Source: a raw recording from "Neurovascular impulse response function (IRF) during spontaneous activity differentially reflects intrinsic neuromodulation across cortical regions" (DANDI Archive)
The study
The authors image the dorsal cortex of awake, head-fixed mice with a wide-field microscope during spontaneous activity, with pupil, whisking and body movement, and ask whether the coupling between neuronal activity and blood vessels depends on neuromodulation and arousal, and how it differs across cortical regions.

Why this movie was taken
It is one of many resting recordings, not chosen for its content, from a male Thy1-jRGECO1a mouse with a GRAB-NE sensor. One hemisphere is shown, front up, midline at right. Panels, left to right: neuronal calcium, norepinephrine, total hemoglobin (blood volume), deoxyhemoglobin; brighter means more, each with its own fixed contrast. These are the authors' processed change-from-baseline movies, smoothed, two frames averaged into one (about 0.2 s per frame), 0 to 37.4 s of a longer run. No stimulus. Whisking was raised at about 12-19.5 s; mean pupil diameter was largest at about 18-19.5 s. Single cells are not resolved; vessel outlines or dimming in panels 1-2 can be artefacts; motion and bleaching were not further corrected. Scale not recorded; the picture may be rotated or mirrored.

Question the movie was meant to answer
How do calcium, norepinephrine, blood volume and deoxyhemoglobin vary over time and across the cortex during spontaneous activity, and how do they relate to one another and to arousal?

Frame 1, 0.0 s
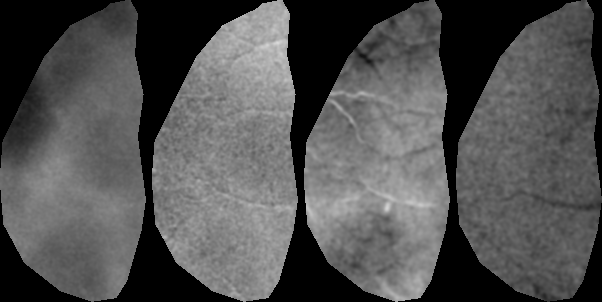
The system is one hemisphere of awake mouse dorsal cortex, where neurons, noradrenergic axons and blood vessels interact. Thy1-driven jRGECO1a reports calcium mainly in excitatory pyramidal neurons, summed over many cells and their neuropil. GRAB-NE reports norepinephrine, which locus coeruleus axons release widely with arousal. From other work, local activity dilates arterioles within about a second, raising total hemoglobin and, as oxygen supply outruns use, lowering deoxyhemoglobin; norepinephrine can also constrict vessels. The recording asks how these influences combine as arousal drifts without a stimulus.

At this moment the cortex is regionally uneven. Calcium is lowest at the anterolateral edge, probably lateral sensorimotor cortex, and higher in the lateral tissue just behind it. Norepinephrine is more even, somewhat higher toward the front, as expected of a diffuse projection. Blood volume is patchy: several surface vessels in the middle of the hemisphere stand above baseline, suggesting dilation, while a posterior patch, probably visual cortex, and some frontal vessels lie below it. Deoxyhemoglobin is nearly uniform, but falls along a posterior vessel reaching the midline, where pial veins drain to the sagittal sinus (PMC11931294). This is consistent with a vein carrying unusually oxygen-rich blood after an earlier inflow. Its faint trace in the norepinephrine signal is probably residual hemoglobin absorption. One frame cannot show which change came first.

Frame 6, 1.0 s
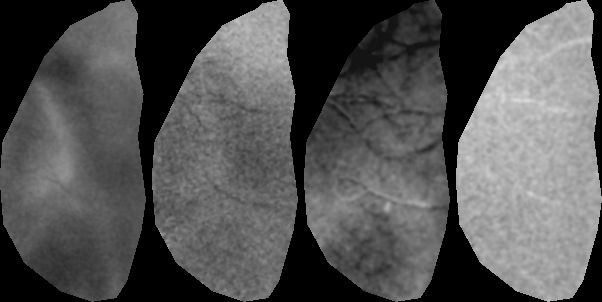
Cortical blood supply is falling behind oxygen use across the whole hemisphere. Deoxyhemoglobin climbs steadily and almost uniformly from the first frame, by about 4 uM in a second, while blood volume drops most strongly at the front. The anterolateral vessels go from above baseline to below it, as expected if a previous dilation is reversing, whereas the posterior vessel near the midline stays raised. Flow has probably slowed, since less blood carries more deoxyhemoglobin, though flow itself is not measured.

Calcium follows a different pattern: the anterolateral low breaks up, and by 1.0 s pyramidal neurons are active along a narrow lateral band, probably somatosensory cortex. That activity is too local and too late to explain the global change, which probably reflects earlier events. Norepinephrine declines across the hemisphere, by about 1% of baseline on average and least at the front, so a fresh surge is not driving constriction, though an earlier one could be. The pupil is well above its run median and shrinking over the first seconds, which also fits arousal that is wearing off.

The posterior vessel's deoxyhemoglobin contrast has reversed, as expected if a vein that carried oxygen-rich blood now receives depleted blood.

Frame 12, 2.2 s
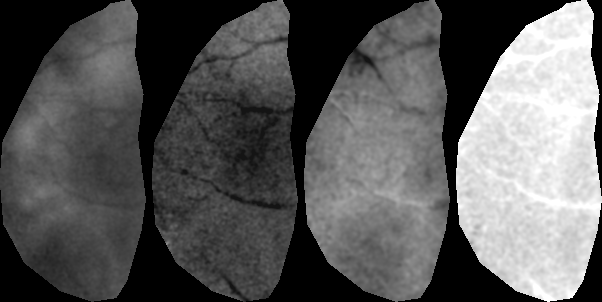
Cortical blood volume is recovering while oxygen depletion deepens. From about 1.4 s the frontal deficit shrinks to one anterolateral vessel cluster and the posterior patch evens out, so arterioles are probably relaxing. Yet deoxyhemoglobin keeps rising until about 1.8 s, then levels off near the display ceiling. It is highest in large vessels running to the midline, including the posterior one, probably veins draining oxygen-poor blood. Renewed inflow has therefore not yet washed it out, as expected if venous oxygenation lags arterial dilation.

Norepinephrine falls, most in medial cortex behind the front, consistent with fading constrictor drive. The vein-shaped dark lines there are hemoglobin absorption, which may exaggerate the wider decline too.

Pyramidal activity leaves the narrow lateral band and flickers among lateral patches, with frontomedial cortex, probably secondary motor, relatively active. This patchwork does not match the widespread vascular change.

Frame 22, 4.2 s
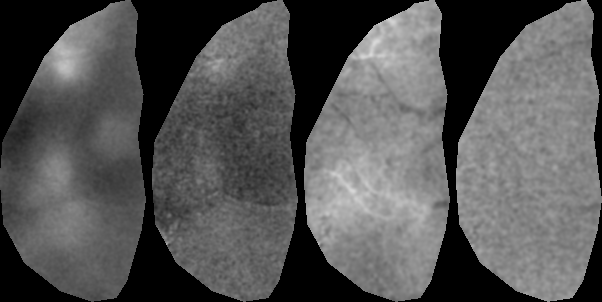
Inflow is now washing out the oxygen debt across the whole hemisphere. Deoxyhemoglobin falls fastest from 2.2 to 3.2 s and levels off by about 3.6 s; the large vessels running to the midline stay raised longest, as expected if veins clear last. This supports the delayed washout suggested earlier.

Pyramidal activity meanwhile becomes focal. An anterolateral patch, probably motor cortex, peaks near 3.2 s, a lateral patch, probably somatosensory, near 3.6 s, and then the anterior one returns. Anterolateral vessels rise above baseline by 3.6 s, and thin branches near the lateral patch by 4.2 s. These lags fit local arteriolar dilation, but the frontal recovery had already begun, and deoxyhemoglobin shows no matching patches.

Norepinephrine stays low in medial cortex even as the venous lines fade, so absorption by deoxyhemoglobin alone does not explain that low. Its faint patches over active calcium sites could be local release or calcium-signal crosstalk.

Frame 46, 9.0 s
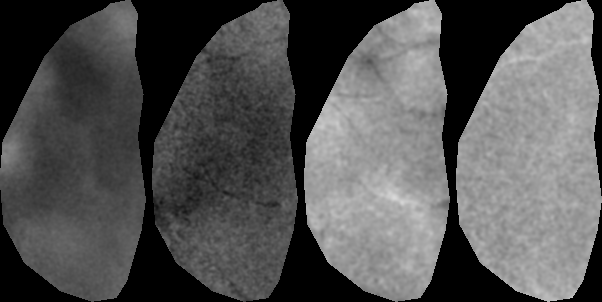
Blood supply overshoots oxygen use, then falls behind it again. Pyramidal activity rises over most of the hemisphere at 4.6-5.0 s, briefly joined by norepinephrine and interrupting the local patchwork. Blood volume then climbs, with posterior branches fullest near 5.4 s, and deoxyhemoglobin reaches its low near 6.0 s; the large vessels running to the midline stay lowest slightly longer. These lags of about a second or less fit a dilation driven by that activity. As volume declines, deoxyhemoglobin rebounds to a high near 8.4 s, so the levelling at 3.6 s was only a pause. A vascular undershoot or vasomotion could explain the rebound.

Pyramidal activity flares anterolaterally at 5.8 s, involves broader frontal cortex by 6.6 s, then occupies a lateral band at 7.4 s, leaving the anterolateral site suppressed. Local coupling is uneven: the 5.8 s flare brings no clear filling, but the probable motor cortex active at 6.6 s fills by about 7.8 s, and lateral tissue fills from 8.0 s. Frontal norepinephrine rises with the activity, so constriction could oppose dilation anterolaterally, but crosstalk remains possible. Norepinephrine then falls widely to about 8.4 s. Its posterior vessel line inverts as deoxyhemoglobin falls there, supporting absorption.

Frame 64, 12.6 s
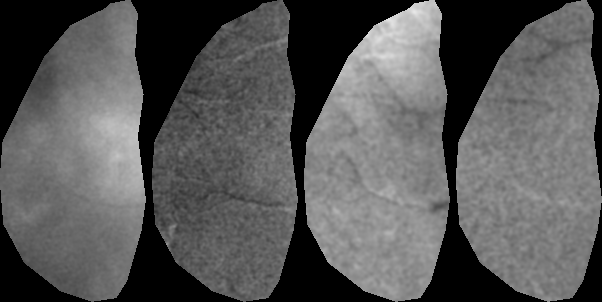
The cortex is switching from local, patchy activity to a broad, aroused pattern. At 9.6 s lateral cortex, probably somatosensory, falls silent just in front of the edge patch that was active at 9.0 s, partly recovers, then goes quiet over a larger area at 10.4-11.6 s beside an active anteromedial band. Such swings, while norepinephrine sinks to a low near 11.6 s, suggest synchronized resting activity. By 12.0 s, as whisking rises, the patchwork dissolves; it flickers back at 12.2-12.4 s, and by 12.6 s pyramidal neurons are broadly active in posteromedial cortex, probably retrosplenial and neighbouring areas. Norepinephrine recovers from 12.0 s, consistent with renewed locus coeruleus drive, though its lateral low may include calcium crosstalk.

The refilling under way at 9.0 s clears deoxyhemoglobin by 9.6 s. Frontal vessels then fill from about 10.2 s, peaking near 12.2 s, and deoxyhemoglobin falls from about 12.0 s, first in the frontal veins: inflow outruns oxygen use. Frontal activity at 9.8-10.2 s precedes this, fitting neurovascular coupling, perhaps aided by low norepinephrine. Posterior volume instead falls to a low near 11.6 s, and its vein stays rich in deoxyhemoglobin until 12.4 s, so the slow swing is no longer hemisphere-wide.

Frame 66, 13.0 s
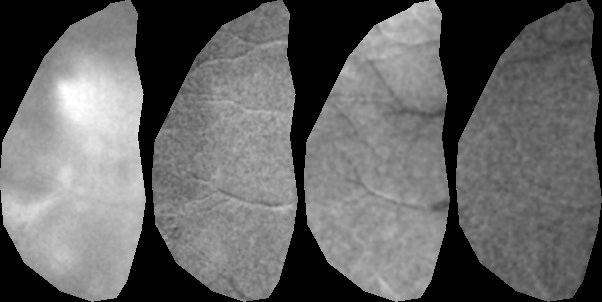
The cortex ignites into broad activity as whisking continues, probably as an arousal or movement onset. Pyramidal activity spreads within 0.4 s from posteromedial cortex into a strong anterior patch, probably motor cortex. A narrow oblique lateral band, probably a sensory area, and a small patch just medial to it join by 12.8 s. The anterolateral edge lags, so recruitment is broad but unequal.

Norepinephrine climbs too, medially first, then across most of the hemisphere by 13.0 s, consistent with a locus coeruleus burst. It reproduces neither the motor peak nor the lateral band, so calcium crosstalk alone is an unlikely cause, though falling hemoglobin absorption could contribute.

Deoxyhemoglobin drops almost everywhere while blood volume does not rise and frontal filling recedes. This is very early for dilation driven by the new activity; faster flow is possible, but flow is unmeasured. Paired bright and dark vessel edges suggest brain motion, so fine vessel changes are unreliable here.

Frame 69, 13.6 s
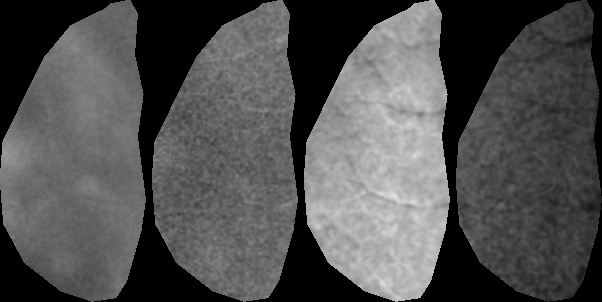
The neuronal burst collapses just as the hemisphere fills with oxygenated blood. Pyramidal calcium falls almost everywhere from 13.0 to 13.6 s. The motor patch fades first, and the lateral band holds until 13.2 s before fading. By 13.6 s only a lateral-edge site and a small patch in posterior cortex stay relatively active, so the ignition was a brief transient although whisking remains raised.

Blood volume climbs from 13.2 s, with fine branches brightening across middle and posterior cortex by 13.6 s, while deoxyhemoglobin drops steeply, deepest in a frontal vessel reaching the midline, probably a vein. This delay of about half a second fits arteriolar dilation driven by the burst. The filling is far broader than the motor peak, and deoxyhemoglobin was already falling before the ignition, so a shared arousal signal probably contributes.

Norepinephrine dims by about 1.5% after 13.2 s, most in middle and lateral cortex. Hemoglobin is a poor explanation: volume had already stepped up by 13.2 s, and falling deoxyhemoglobin should brighten the sensor. The dip follows calcium instead, so crosstalk, motion or fast clearance may contribute, and the earlier rise is not secure evidence of a locus coeruleus burst.

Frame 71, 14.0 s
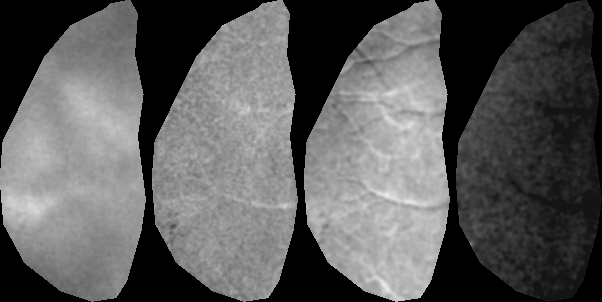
A second wave of pyramidal activity follows the first within a second, so whisking accompanies repeated bursts rather than one transient. By 13.8 s calcium rises in an anteromedial band, probably motor cortex, and in a posterolateral patch, probably a sensory area, joined toward the midline by a faint arc. By 14.0 s lateral cortex, probably somatosensory, joins, while the posterolateral patch strengthens and the frontal tip lags.

Oxygen supply still outruns use: deoxyhemoglobin keeps falling to about 4 uM below baseline at 14.0 s, most in medial cortex and the posterior vein reaching the midline, as expected of washout after the first burst. Blood volume stays high but slips back, especially anterolaterally, so faster flow may be contributing. Paired vessel edges suggest motion, making local vessel changes unreliable.

Norepinephrine rises broadly without matching the calcium patches, consistent with diffuse release. However, its dip and rebound follow the timing of calcium, while blood volume barely changes. Its bright posterior vessel coincides with falling deoxyhemoglobin, so reduced absorption probably adds to the rise.

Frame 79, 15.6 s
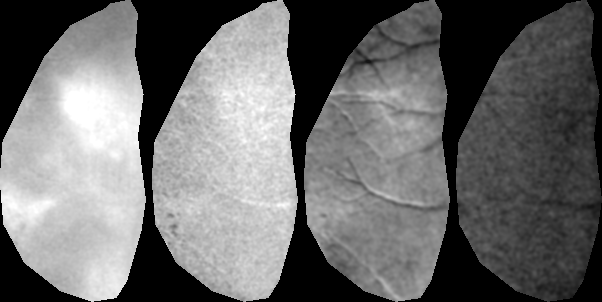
The cortex enters its strongest activation so far while its blood supply drains. After a plateau to 14.4 s and a slight lull at 14.6-14.8 s, pyramidal activity builds along the anteromedial band, with quieter lateral cortex beside it. By 15.4 s it spreads across the hemisphere, peaking in the probable motor patch at 15.6 s. The wave at 14.0 s was therefore mainly a prelude.

Norepinephrine plateaus from 14.4 to 15.0 s, higher medially toward the front, then jumps almost everywhere by 15.4 s. Its spread beyond the motor patch fits locus coeruleus release. The earlier volume fall, to 14.6 s, brought only a small rise, so absorption alone is an unlikely cause, though calcium crosstalk may contribute.

Blood volume falls from 14.0 s, most in frontal vessels although frontal neurons are more active, and deoxyhemoglobin partly rebounds by 15.2 s. This decline precedes the norepinephrine jump, which cannot have started it but could sustain constriction. Branches entering from the lateral edge, probably arteries, and tissue around the motor patch stay filled, suggesting local dilation opposing the wider emptying. The posterior draining vein instead loses volume by 15.4 s. In other work large veins empty early in locomotion, before arteries fill (PMC11931294), though motion may exaggerate this.

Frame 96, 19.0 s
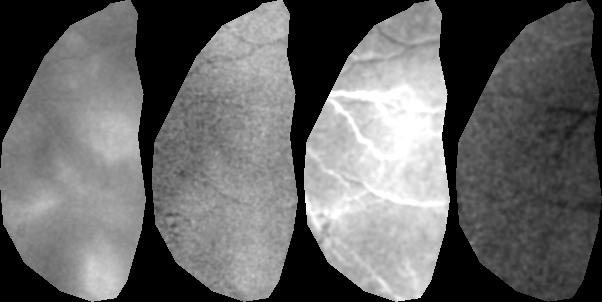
The cortex answers its strongest neuronal bursts with two pulses of arterial filling that reach tissue and veins. Pyramidal calcium dips at 16.2 s, then peaks at 16.8 s in anteromedial cortex and an oblique lateral band, while posterior cortex lags. It fades by 17.8 s and rebounds at 18.2-18.8 s. Norepinephrine follows the same two-peaked course more broadly, consistent with locus coeruleus release. Its first peak, about 5% above baseline, comes while deoxyhemoglobin rises, and calcium crosstalk of 3-9% in a comparable system (PMC11177117) is too small to explain it.

Branches entering from the lateral edge, probably middle cerebral arteries, stand out increasingly, then fill steeply from 16.8 to 17.8 s together with tissue. They show no matching deoxyhemoglobin rise, whereas vessels draining to the midline do at 17.2 s, fitting brief oxygen debt. Volume dips at 18.4 s, then surges by 19.0 s, most over recently active anteromedial cortex; its vein clears of deoxyhemoglobin and frontal vessels fill last.

Each pulse follows its calcium rise by roughly a second, fitting neurovascular coupling. From 17.0 s norepinephrine and volume move in opposite directions, which could mean relaxing constriction or merely blood absorbing the sensor's light. Pupils are largest as both neural signals subside, suggesting they lag.

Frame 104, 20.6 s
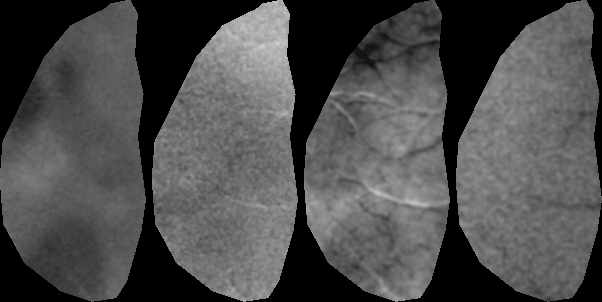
The cortex leaves its aroused state as the oxygenated blood wave drains. Pyramidal activity persists in anteromedial and posterior patches until 19.2 s. It then collapses as whisking ends, and by 20.4 s a lateral patch, probably somatosensory, is active between suppressed anterolateral and posterior cortex, resembling the earlier resting patchwork.

Blood volume peaks near 19.2 s, less than a second after the last pyramidal burst, then falls everywhere; lateral arterial branches thin and frontal vessels drop lowest by 20.6 s. Deoxyhemoglobin bottoms later, about 19.6 s, deepest in vessels reaching the midline, and rebounds through tissue by 20.4 s while these vessels lag. This supports arterial filling with delayed venous washout.

Norepinephrine declines in middle cortex but nearly holds its level frontally, where emptying is greatest. This fits lingering constriction there, but less blood also absorbs less fluorescence, so the difference may be partly optical.

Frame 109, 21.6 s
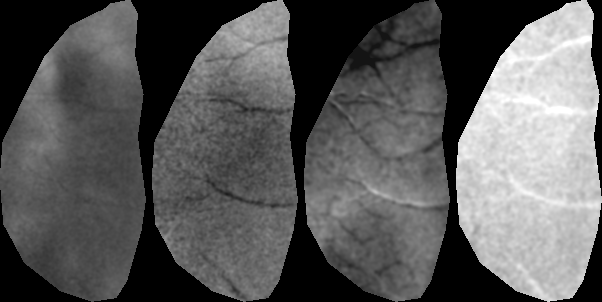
The cortex swings from oxygen surplus to oxygen debt as the post-arousal blood wave drains. Deoxyhemoglobin climbs through tissue across the hemisphere at a steady 5 uM per second, peaking near 21.6 s, and the large draining vessels change from lowest to highest. Their lateral stretches rise by 21.2 s and their midline ends later, fitting veins that carry depleted blood medially. Lateral arterial branches keep thinning, so reduced inflow probably contributes. Frontal vessels empty most at about 21.0-21.2 s, then recover slightly.

Pyramidal activity stays patchy, too weak to explain such a uniform rise by oxygen use alone. The lateral patch reaches forward at 20.8 s and fades by 21.2 s while an anterolateral site, probably motor cortex, deepens in suppression. By 21.6 s activity resumes around it.

Norepinephrine falls medially behind the front but stays higher frontally, consistent with residual constrictor drive there. Its venous lines darken as deoxyhemoglobin rises, so absorption probably exaggerates the decline.

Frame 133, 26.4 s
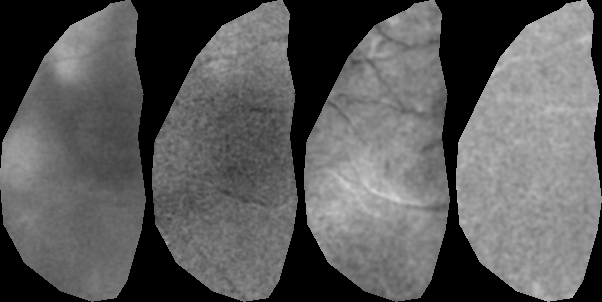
The cortex repays its oxygen debt in two steps and settles into resting, patchy activity as noradrenergic tone stays low. Deoxyhemoglobin falls sharply between 21.6 and 22.4 s, rebounds slightly by 23.4 s after blood volume dips at 23.0 s, then falls until about 24.8 s, when the midline-draining veins blend into tissue. Frontal vessels refill, lose volume in the same dip, and refill again, so renewed inflow probably drives the washout.

Pyramidal activity gathers in a lateral patch at 23.2 s, probably somatosensory cortex, shrinks by 23.6 s, then flares much more strongly at 24.2-24.4 s before nearly disappearing at 24.8 s. Posterolateral tissue fills modestly from 23.6 s, but the stronger flare adds little, so local coupling is weak or variable here. The anterolateral site flips from suppressed to active by 24.0 s and peaks at 25.2-25.8 s, and a nearby vessel brightens by 26.4 s. However, frontal refilling began while that site was quiet, so fading constriction may contribute.

Norepinephrine stays low medially apart from brief rises near 22.8 and 24.4 s, then partly recovers. This low outlasts the deoxyhemoglobin peak, so absorption alone does not explain it. Its faint anterolateral patch at 26.4 s could be calcium crosstalk.

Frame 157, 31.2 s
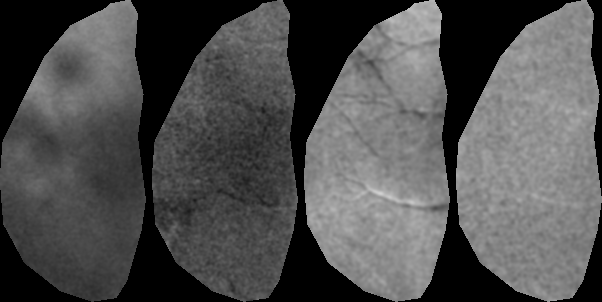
Noradrenergic tone sinks to a deep low while vessels fill, without the oxygen surplus that followed arousal. Posterior vessels and tissue are fullest at 27.2 s as deoxyhemoglobin drops across the hemisphere, about a second after the lateral pyramidal activity. This fits neurovascular coupling, but the drop extends well beyond the active patches. It reverses by 28.0-28.8 s as filling recedes.

Pyramidal activity moves to a lateral-edge band at 28.0 s, narrows at 28.8 s and fades by 29.6 s, with no clear local filling there. By 31.2 s it surrounds a quiet anterolateral spot, resembling earlier resting patchwork.

Norepinephrine falls from 28.0 to 29.6 s, deepest in middle and medial cortex, then partly recovers, so the recovery I noted at 26.4 s was brief. Hemoglobin changes little then, so absorption alone is unlikely. Frontal tissue fills from 29.6 s, and filling is broader by 31.2 s, consistent with relaxed constriction. Deoxyhemoglobin stays nearly level, suggesting oxygen supply and use are roughly matched.

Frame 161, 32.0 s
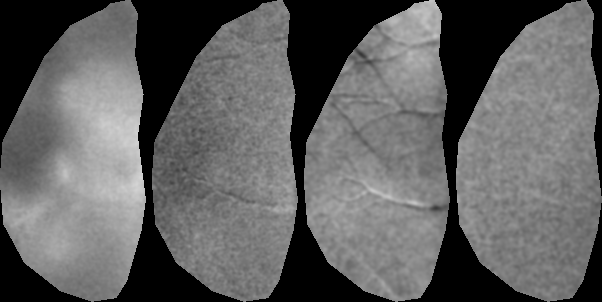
The cortex switches abruptly from resting patchwork to broad activation. Pyramidal calcium fades to a widespread low by 31.6 s, then ignites at 31.8 s, strongest just behind the previously quiet anterolateral spot, probably in motor cortex. By 32.0 s the peak shifts into medial and posteromedial cortex, reversing the posterior-to-anterior order of the 12.6-13.0 s ignition, although one frame separates the two sites. Lateral cortex, probably somatosensory, stays suppressed except for a small active focus at its medial border. Whisking averages about twice its median in this 1.5 s while the pupil hardly changes, so a small movement or brief arousal is likely.

Norepinephrine also bottoms at 31.4-31.6 s, then rises by nearly 3%, frontally and medially first, while lateral cortex lags. It follows calcium's timing and broad layout, so crosstalk could contribute. In a comparable two-sensor system jRGECO1a supplied only 3-9% of the green signal (PMC11177117), too little for this rise, so renewed locus coeruleus drive is more plausible. Hemoglobin changes too little to explain it.

Blood has not yet answered: deoxyhemoglobin stays nearly level and volume shows no filling, as expected so early. Frontal and middle vessels darken suddenly at 32.0 s, which could be early constriction, but brain motion is as likely.

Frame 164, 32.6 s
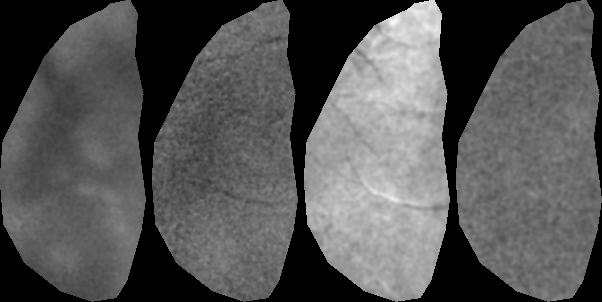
The brief activation ends and the hemisphere fills with oxygenated blood, repeating the 13.0-13.6 s sequence. Pyramidal activity reaches a posterolateral patch, probably visual cortex, by 32.2 s while anteromedial cortex fades. It then collapses almost everywhere by 32.4 s, leaving an oblique anterolateral-to-lateral trough and a weak arc in posteromedial cortex.

Tissue blood volume begins rising at 32.4 s and climbs steeply by 32.6 s, most at the front, as deoxyhemoglobin falls nearly uniformly. This lag of about half a second after ignition fits arteriolar dilation. The filling covers even lateral cortex that stayed quiet, so a shared arousal signal probably contributes. Several frontal and middle vessels stay darker than the filling tissue. The oblique frontal one has no deoxyhemoglobin counterpart, so it is probably not a vein; an artery that fails to dilate, or motion, remains possible.

Norepinephrine briefly shows the posterolateral patch, then dims widely. The local match suggests some calcium crosstalk or release at active sites. Rising hemoglobin absorption may deepen the fall, so its speed is not a clean measure of norepinephrine clearance.

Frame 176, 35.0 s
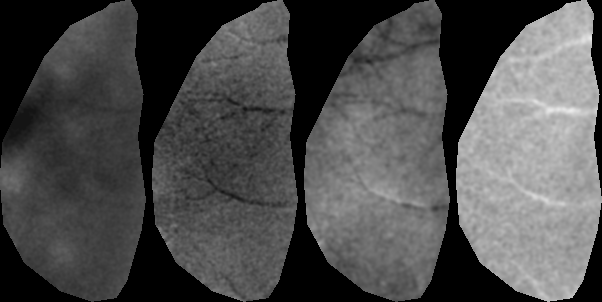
The cortex swings from oxygen surplus into debt as the blood wave drains, repeating the post-arousal sequence of 20.6-21.6 s. Deoxyhemoglobin bottoms near 33.2 s, deepest in midline-draining veins, while blood volume is already receding. By 34.2-34.6 s, branches from the lateral edge are depleted, probably constricted arteries. Deoxyhemoglobin climbs across tissue, and the veins stand out brightly by 35.0 s.

Pyramidal neurons first fall silent across almost the whole hemisphere, reaching the deepest calcium low so far at 33.2 s, strongest anterolaterally. This pause follows the activation by about a second and could reflect network inhibition or a synchronized silent state. Alternating patches then return: anterolateral cortex is active at 33.8 s and suppressed again at 34.2 s, as lateral and anteromedial patches activate at 34.4-34.6 s. Middle and lateral tissue refills from 34.8 s, fitting local coupling, whereas the 33.8 s frontal burst brings no clear filling.

Norepinephrine's frontal rise at 33.8 s matches calcium, so crosstalk may contribute, and it follows the onset of emptying, so it did not trigger it. Its later medial low is probably exaggerated by absorption.

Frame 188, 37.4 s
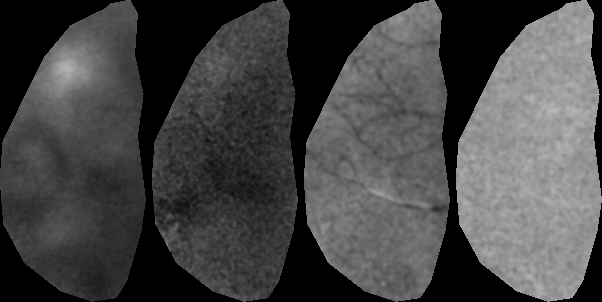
The cortex repays its oxygen debt within a second, then begins emptying again while noradrenergic tone stays low. Middle and lateral tissue fills abruptly by 35.4 s, about a second after lateral pyramidal activity at 34.4-34.6 s, and frontal tissue returns to baseline by 35.6 s. Deoxyhemoglobin drops steeply over the same interval until the veins blend into tissue, consistent with renewed inflow washing them out.

Pyramidal activity spreads from a lateral patch, probably somatosensory, into anteromedial cortex at 35.8 s, then fades to a widespread low by 36.6 s. Blood volume slips back at 35.8 s and again by 37.0 s, and deoxyhemoglobin climbs from 37.0 s, fitting waning dilation. Anterolateral cortex then reactivates, and a probable motor patch peaks at 37.4 s, too late to show its vascular response.

Norepinephrine is lowest near 36.6 s and stays low medially after the venous lines fade, so absorption alone does not account for the low. Emptying thus needs no fresh noradrenergic surge; the faint frontal patch at 37.4 s may be calcium crosstalk.

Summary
Pyramidal neurons, noradrenergic axons and blood vessels interact across this hemisphere. Local activity can dilate arterioles, while arousal adds widespread neural and vascular changes.

Until about 12 s, pyramidal activity was mostly patchy, apart from a broad rise at 4.6-5.0 s, while deoxyhemoglobin swung slowly across the hemisphere. As whisking rose, activity ignited at 12.6-13.0 s, collapsed by 13.6 s, then grew into stronger bursts at 15.6 and 16.8 s, with a smaller one at 18.2-18.8 s. Norepinephrine rose broadly with these. Deoxyhemoglobin fell to a low at 14.0 s. Frontal vessels emptied from 14 to 17 s while lateral arterial branches stayed filled. Blood then filled arteries and tissue in two pulses, near 17.8 and 19.2 s; deoxyhemoglobin reached a second low near 19.6 s, with veins clearing deepest.

When whisking ended, volume drained and deoxyhemoglobin rebounded by 21.6 s. Patchy activity returned with low norepinephrine. A briefer ignition at 31.8-32.2 s, with weaker whisking, repeated the cycle: filling at 32.6 s, a hemisphere-wide pyramidal silence at 33.2 s, depletion by 35.0 s and refilling by 35.6 s. The movie ends with an active probable motor patch.

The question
The movie answers this partly. Calcium was fastest and most regional; norepinephrine was broader; deoxyhemoglobin was the most uniform, apart from veins; blood volume combined broad swings with vessel-specific changes. Arousal linked them most clearly: calcium and norepinephrine peaked at 16.8 s, followed by filling at 17.2-19.2 s. Filling lagged activity by roughly 0.5-1 s (13.0-13.6, 16.8-17.8, 32.0-32.6 s).

At rest, local calcium predicted local filling about a second later in lateral, motor and anterolateral cortex alike, but single events varied: filling followed activity at 3.0, 6.6 and 34.4 s, and hardly at 5.8, 24.4 and 33.8 s. A stable regional difference is therefore not shown, except that frontal vessels emptied during sustained arousal. Crosstalk is probably too small to create the main norepinephrine rise (PMC11177117). Norepinephrine's vascular effect remains unresolved, because absorption and motion contribute and arousal episodes are few.

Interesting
1. The two broad ignitions ran in opposite directions: posteromedial to motor cortex at 12.6-13.0 s, motor to posteromedial at 31.8-32.0 s. Both came with whisking, but only the first with pupil dilation, so they may differ in arousal. The order rests on one or two frames each, and the cause is a guess. Test by aligning many ignitions to whisking, body movement and pupil.

2. Oxygen surplus was followed within about two seconds by hemisphere-wide debt (19.6-21.6, 33.2-35.0 s), and a similar rebound occurred at 6.0-8.4 s outside raised whisking, also after broad activity. After 14.0 s, with activity sustained, no debt followed. This could reflect a vascular undershoot or vasomotion. The pattern is clear, the mechanism uncertain. Test with flow measurements and spectral analysis across longer runs.

3. One anterolateral site repeatedly alternated between suppression and activity; it was quiet inside an active surround at 31.2 s, yet an active centre at 37.4 s. Local inhibition or switching sensorimotor networks could explain this. I am moderately sure of the alternation, not the mechanism. Test by mapping the area, then imaging or silencing its interneurons.

